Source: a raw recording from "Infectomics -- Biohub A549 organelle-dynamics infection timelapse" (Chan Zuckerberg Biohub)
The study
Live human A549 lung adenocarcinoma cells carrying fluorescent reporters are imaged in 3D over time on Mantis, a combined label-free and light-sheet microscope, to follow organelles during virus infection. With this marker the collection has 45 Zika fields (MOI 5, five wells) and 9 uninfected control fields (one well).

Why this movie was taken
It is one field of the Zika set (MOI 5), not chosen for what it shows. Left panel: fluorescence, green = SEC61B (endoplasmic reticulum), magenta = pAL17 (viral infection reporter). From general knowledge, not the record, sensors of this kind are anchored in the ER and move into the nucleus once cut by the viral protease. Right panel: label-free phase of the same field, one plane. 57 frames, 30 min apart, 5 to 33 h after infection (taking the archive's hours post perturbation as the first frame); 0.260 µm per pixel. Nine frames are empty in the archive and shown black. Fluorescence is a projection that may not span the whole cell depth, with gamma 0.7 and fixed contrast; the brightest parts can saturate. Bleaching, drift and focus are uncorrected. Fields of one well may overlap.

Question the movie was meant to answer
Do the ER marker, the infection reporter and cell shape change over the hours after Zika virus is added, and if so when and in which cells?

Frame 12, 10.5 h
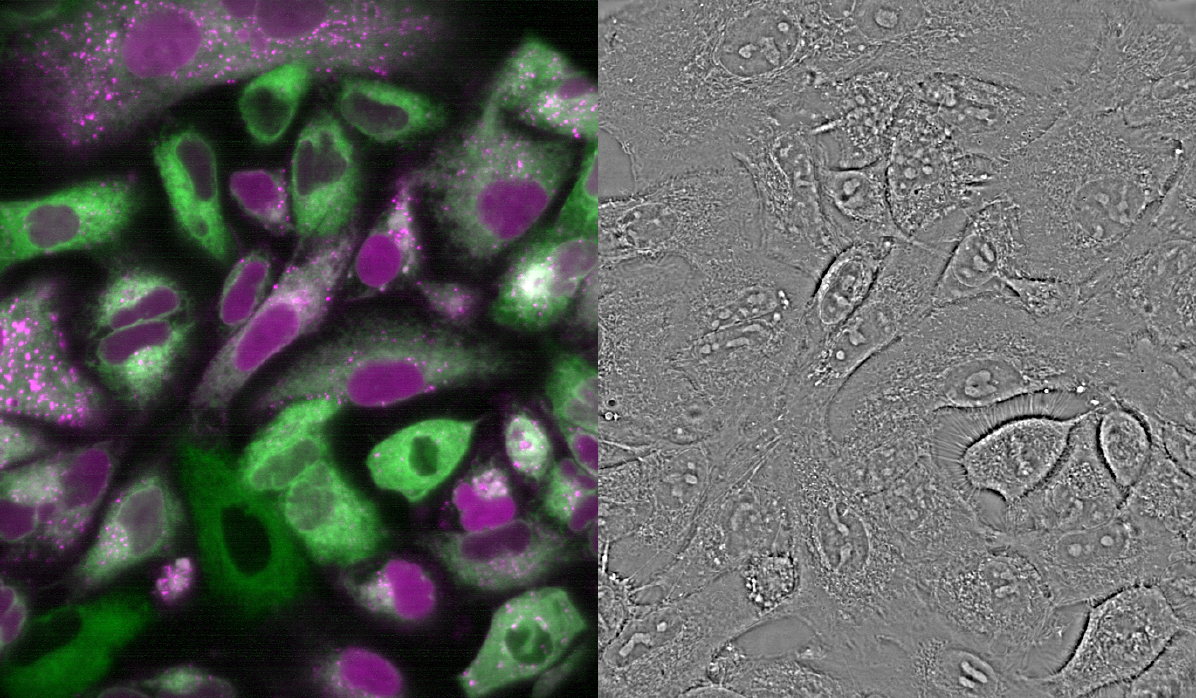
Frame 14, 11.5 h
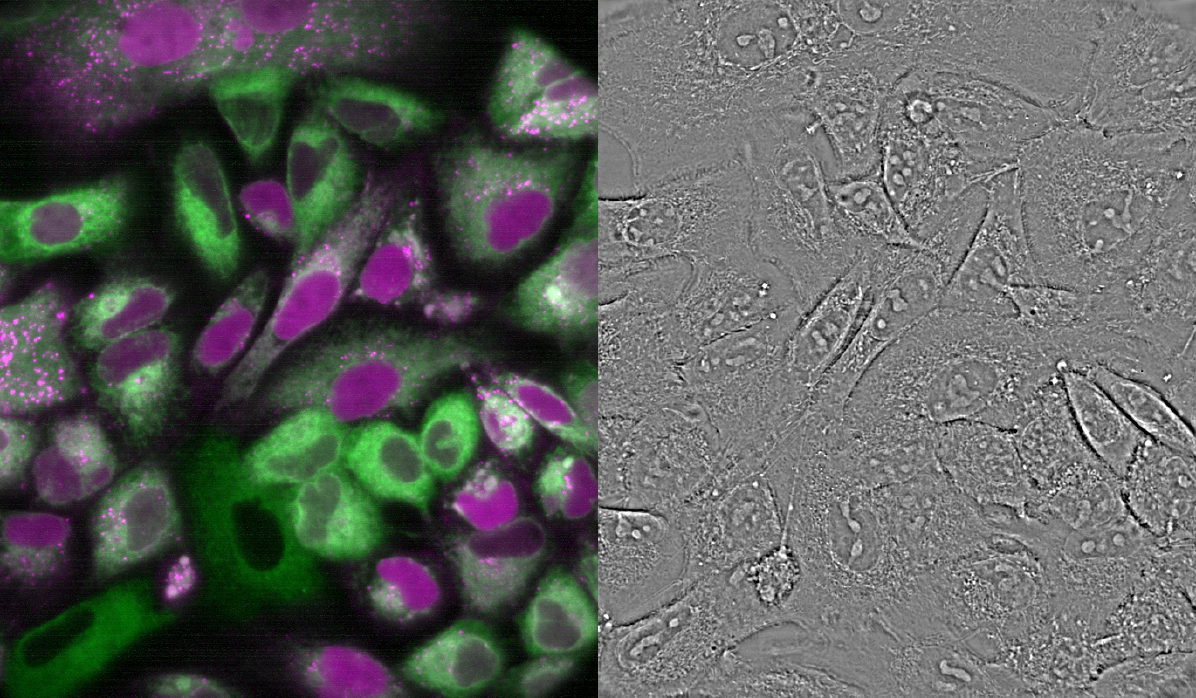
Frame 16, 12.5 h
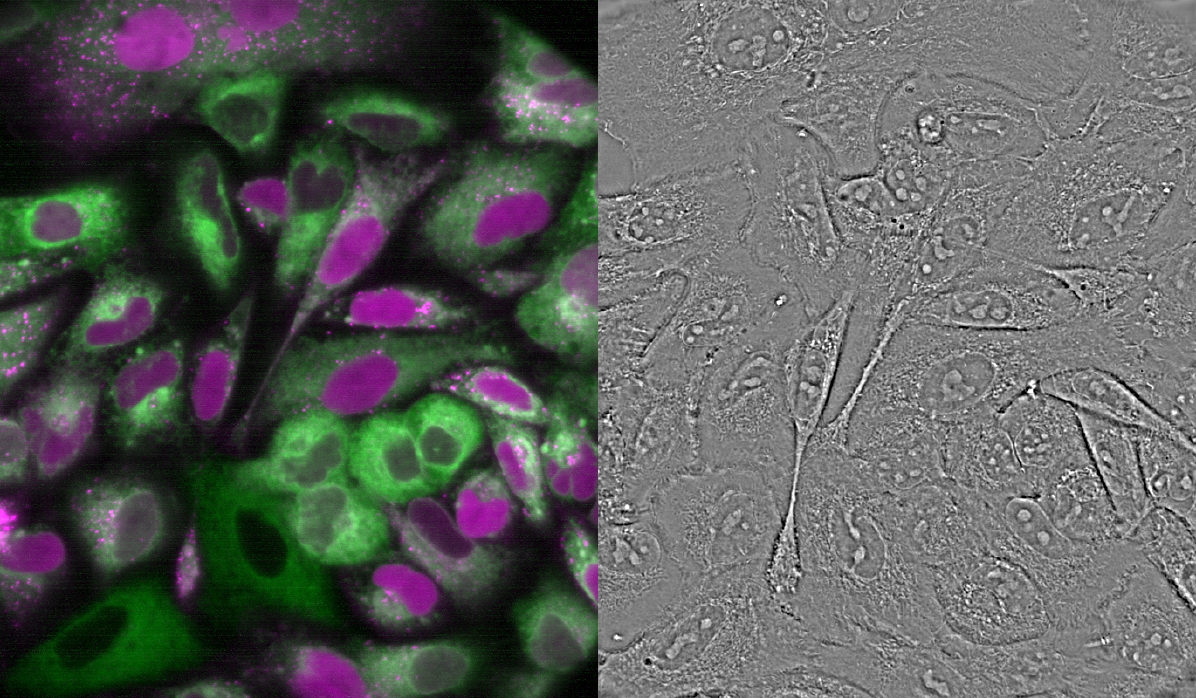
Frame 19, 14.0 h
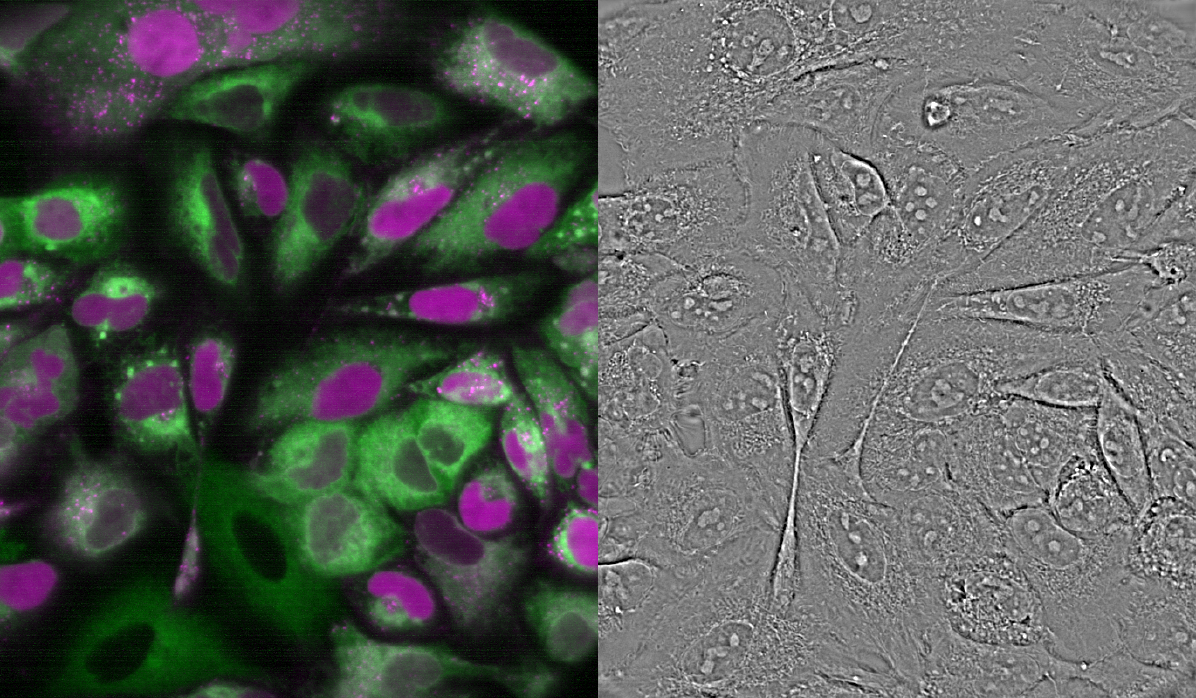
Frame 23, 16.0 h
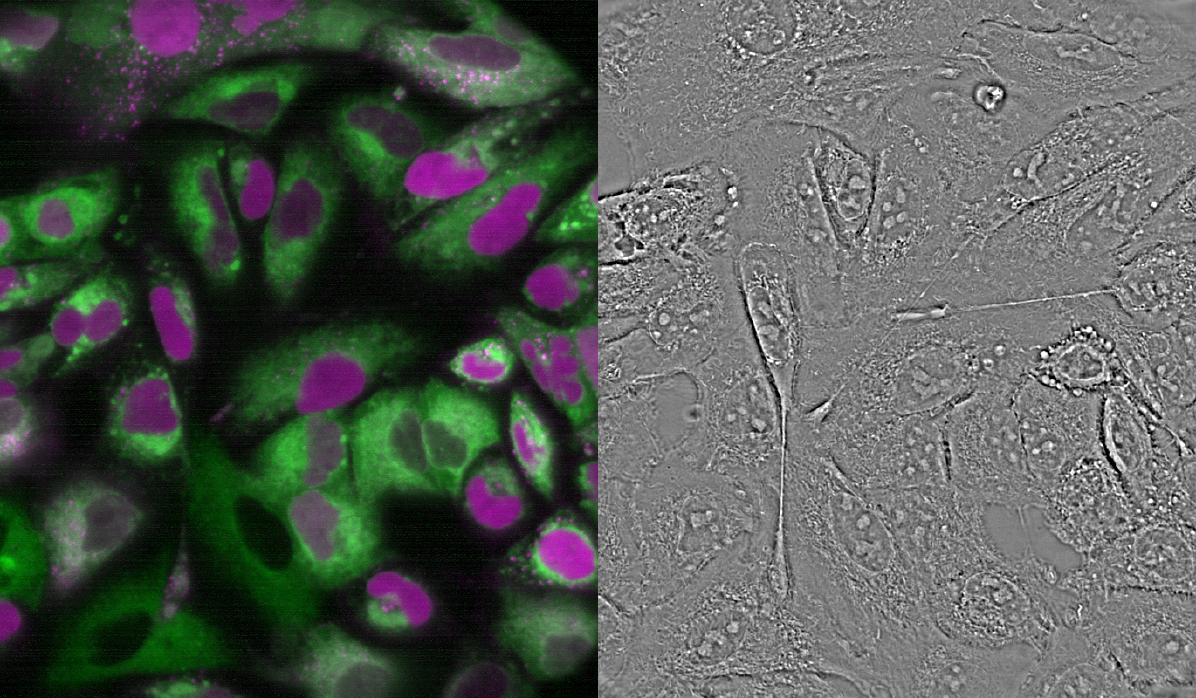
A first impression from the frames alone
Sister cells seem to share their infection fate: one pair converts from about 14 h, while the touching pair stays unconverted to 33 h. Seen: the two pale sisters keep cytoplasmic pAL17, nuclei dimmer than cytoplasm, largely even SEC61B and a spread shape to the end, while in contact for many hours with a strongly converted cell. The sisters born at 8.0 h both convert within a few hours of each other and both form ER masses. Two other sisters at lower right were the first in the field to convert. Known: sisters inherit similar protein content, and all mothers were exposed to virus before dividing. Inference: resistance or delay may be inherited from the mother, for example through interferon state, receptor or host-factor level, or lack of a founding infection. Contact alone did not pass on a visible infection in over 15 h. Sisters also inherit the same reporter levels, and a few pairs could match by chance.

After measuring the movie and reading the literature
One sensor-negative sister pair beside a converted pair
In one Zika-exposed field, two sister cells kept their infection sensor off for the 22 hours after their birth while the sister pair touching them switched on, but whether sisters share infection fate more than ordinary neighbours do was not tested.

What could not be tested comes first. The claim that sisters share infection fate needs sister gaps compared with adjacent unrelated cells of matched sensor level, in many fields, and a stain for viral RNA. None of these was done. What follows is a confirmed local case and a weak general hint.

The sensor, by general knowledge, leaves the ER for the nucleus when the viral protease cuts it. Of two touching sister pairs, one (A, 2 of 2 cells, born 8.0 h) converts at about 13.5-15.5 h and gathers its ER marker into masses. The other (P, 2 of 2 cells, born about 11 h) does not convert by 33 h: nuclear over cytoplasmic signal ends at 0.50 and 0.53, against 20.8 in one A sister. One P cell rose to 0.97 at 18.5 h before falling again. Bleaching is strong across the field but cannot brighten one nucleus and dim its neighbour. The projection mixes cytoplasm into nuclei and could hide weak import in P; it should not create the contrast. The mothers had similar cytoplasmic sensor, although A's mother had the higher nuclear ratio, one disc each. The uninfected field showed no conversion.

Other cells in the field also stayed unconverted: one sister of a second pair (Q) until it fragmented at about 28 h, its sister followed only to 14.5 h, and at least two cells at the left edge. With that many negatives, at least one doubly negative pair among 5 to 12 has roughly an 18-39% chance. P alone is therefore not evidence of inheritance.

Timing gives a hint. Across five Zika fields, 6 of 7 timed converting pairs have gaps of about 2 h or less; the B3 pair, already finishing division at frame 1, differs by 3-4.5 h. The mean gap is 1.1 h against 2.1 h on random re-pairing, p about 0.035. Re-pairing crossed fields, pairs were chosen because they could be followed, and one gap is marginal. I withdraw an earlier main-field test because it counted Q as followed to the end.

Inheritance of the mother's infection stage is my leading inference at about 40%, with chance close behind. Contact with A does not show resistance, since virus reaching P was not measured, and P may be infected but unreported. The nearest paper opened reports heritable interferon responder fates in mouse fibroblasts, without virus and with sisterhood assumed. No paper accompanies the record. What is left as new is filmed sisters under Zika, in few pairs.

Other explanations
1. Chance plus selection (about 35%). FOR: with a rough eye estimate of 6 unconverted among 30 cells, one pair is doubly unconverted with probability 0.04, so at least one in 5 pairs has about an 18% chance and in 12 pairs about 39% (arithmetic from 0.04). P was picked because it matched. AGAINST: close timing in 6 of 7 converting pairs.
2. Shared neighbourhood, local dose or interferon (about 15%). FOR: sisters lie together; no matched-neighbour test. AGAINST: A touches P and converts.
3. Inherited sensor properties, such as poor cleavage or import (about 10%). FOR: no independent infection marker; a weak import could be missed. AGAINST: A and P mothers have similar cytoplasmic sensor and sensor/ER ratio, and P's ER also stays even.
4. Bleaching, focus, gamma or projection as the whole cause: unlikely. Sensor signal falls across the field, yet A2's nucleus brightens threefold in the same frames as P's dim. The projection adds cytoplasm above and below to each nucleus and pulls N/C towards 1; it may hide weak import in P but should not give opposite trends in touching cells. The 30 min interval and missing frame 9 limit gaps to 0.5 h or worse. Excerpting matters: 5 of 45 Zika fields, and only pairs that could be followed.
If the similar, adjacent A and P mothers were themselves sisters (before the movie, unknowable), the case would speak against inheritance.

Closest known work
Nearest opened: PMC9910831 (passages). Transiently heritable fates help decide which mouse fibroblasts respond first with type I interferon; neighbouring responders, assumed to be sisters, mostly have similar IRF7 translocation. Same: sister similarity in an antiviral readout. Differs: poly(I:C), no virus, sisterhood assumed; its sister percentages did not differ significantly between unstimulated and stimulated cells. Left as new here: filmed sisters under Zika with a protease sensor, as 8 main pairs or fewer and without a neighbour control.
Abstract only: PMC9640912, protease-cleaved reporter and ER imaging in single live dengue-infected cells; PMC10754076, flavivirus gathers ER into perinuclear compartments, like A's masses; PMC6039982, lineage correlations in A549 under a toxin; PMC6418128, correlated transcription in sisters; PMC7290589, interferon restricts Zika in A549.
Five short searches found no flavivirus sister-cell study, which is weak evidence of absence.

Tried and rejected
Main-field permutation including P and Q as never-converting (p about 0.009): withdrawn, because Q1 was not followed and Q2 was lost at 28 h. The two-or-more-pairs calculations in a check are withdrawn for the same reason.
Automatic tracker: merged P1 with P2, merged the A4 pair after about 17 h, jumped on M3a, Q1, M2b early and B2's lower sister late. B3's later sister has no tracker values from 10.5 to 13.5 h, reads 1.38 at 14 h, but 0.71 by hand at 15 h and 1.33 at 16 h, hence the 3-4.5 h range. One A4 sister hovers at 1.02-1.07 from 15 to 16.5 h, so that gap is marginal.
Left out of the test: M3 (tracking) and the A4 pair born about 7 h (about 0.5-1 h apart at first crossing and by eye, but one sister's later trace reads 0.63-0.69 at the wrong position).
B3 and M1 are called sisters from the end of a division already under way at frame 1; their birth was not filmed from the mother.
A4 lower-right cells with opposite outcomes entered separately, and A4 top-left cells differ in timing but their birth was not seen: not counted either way. Divisions of already converting B2 mothers: uninformative.
Frames: only frame 9 is black in the decoded files, not nine; no duplicates.

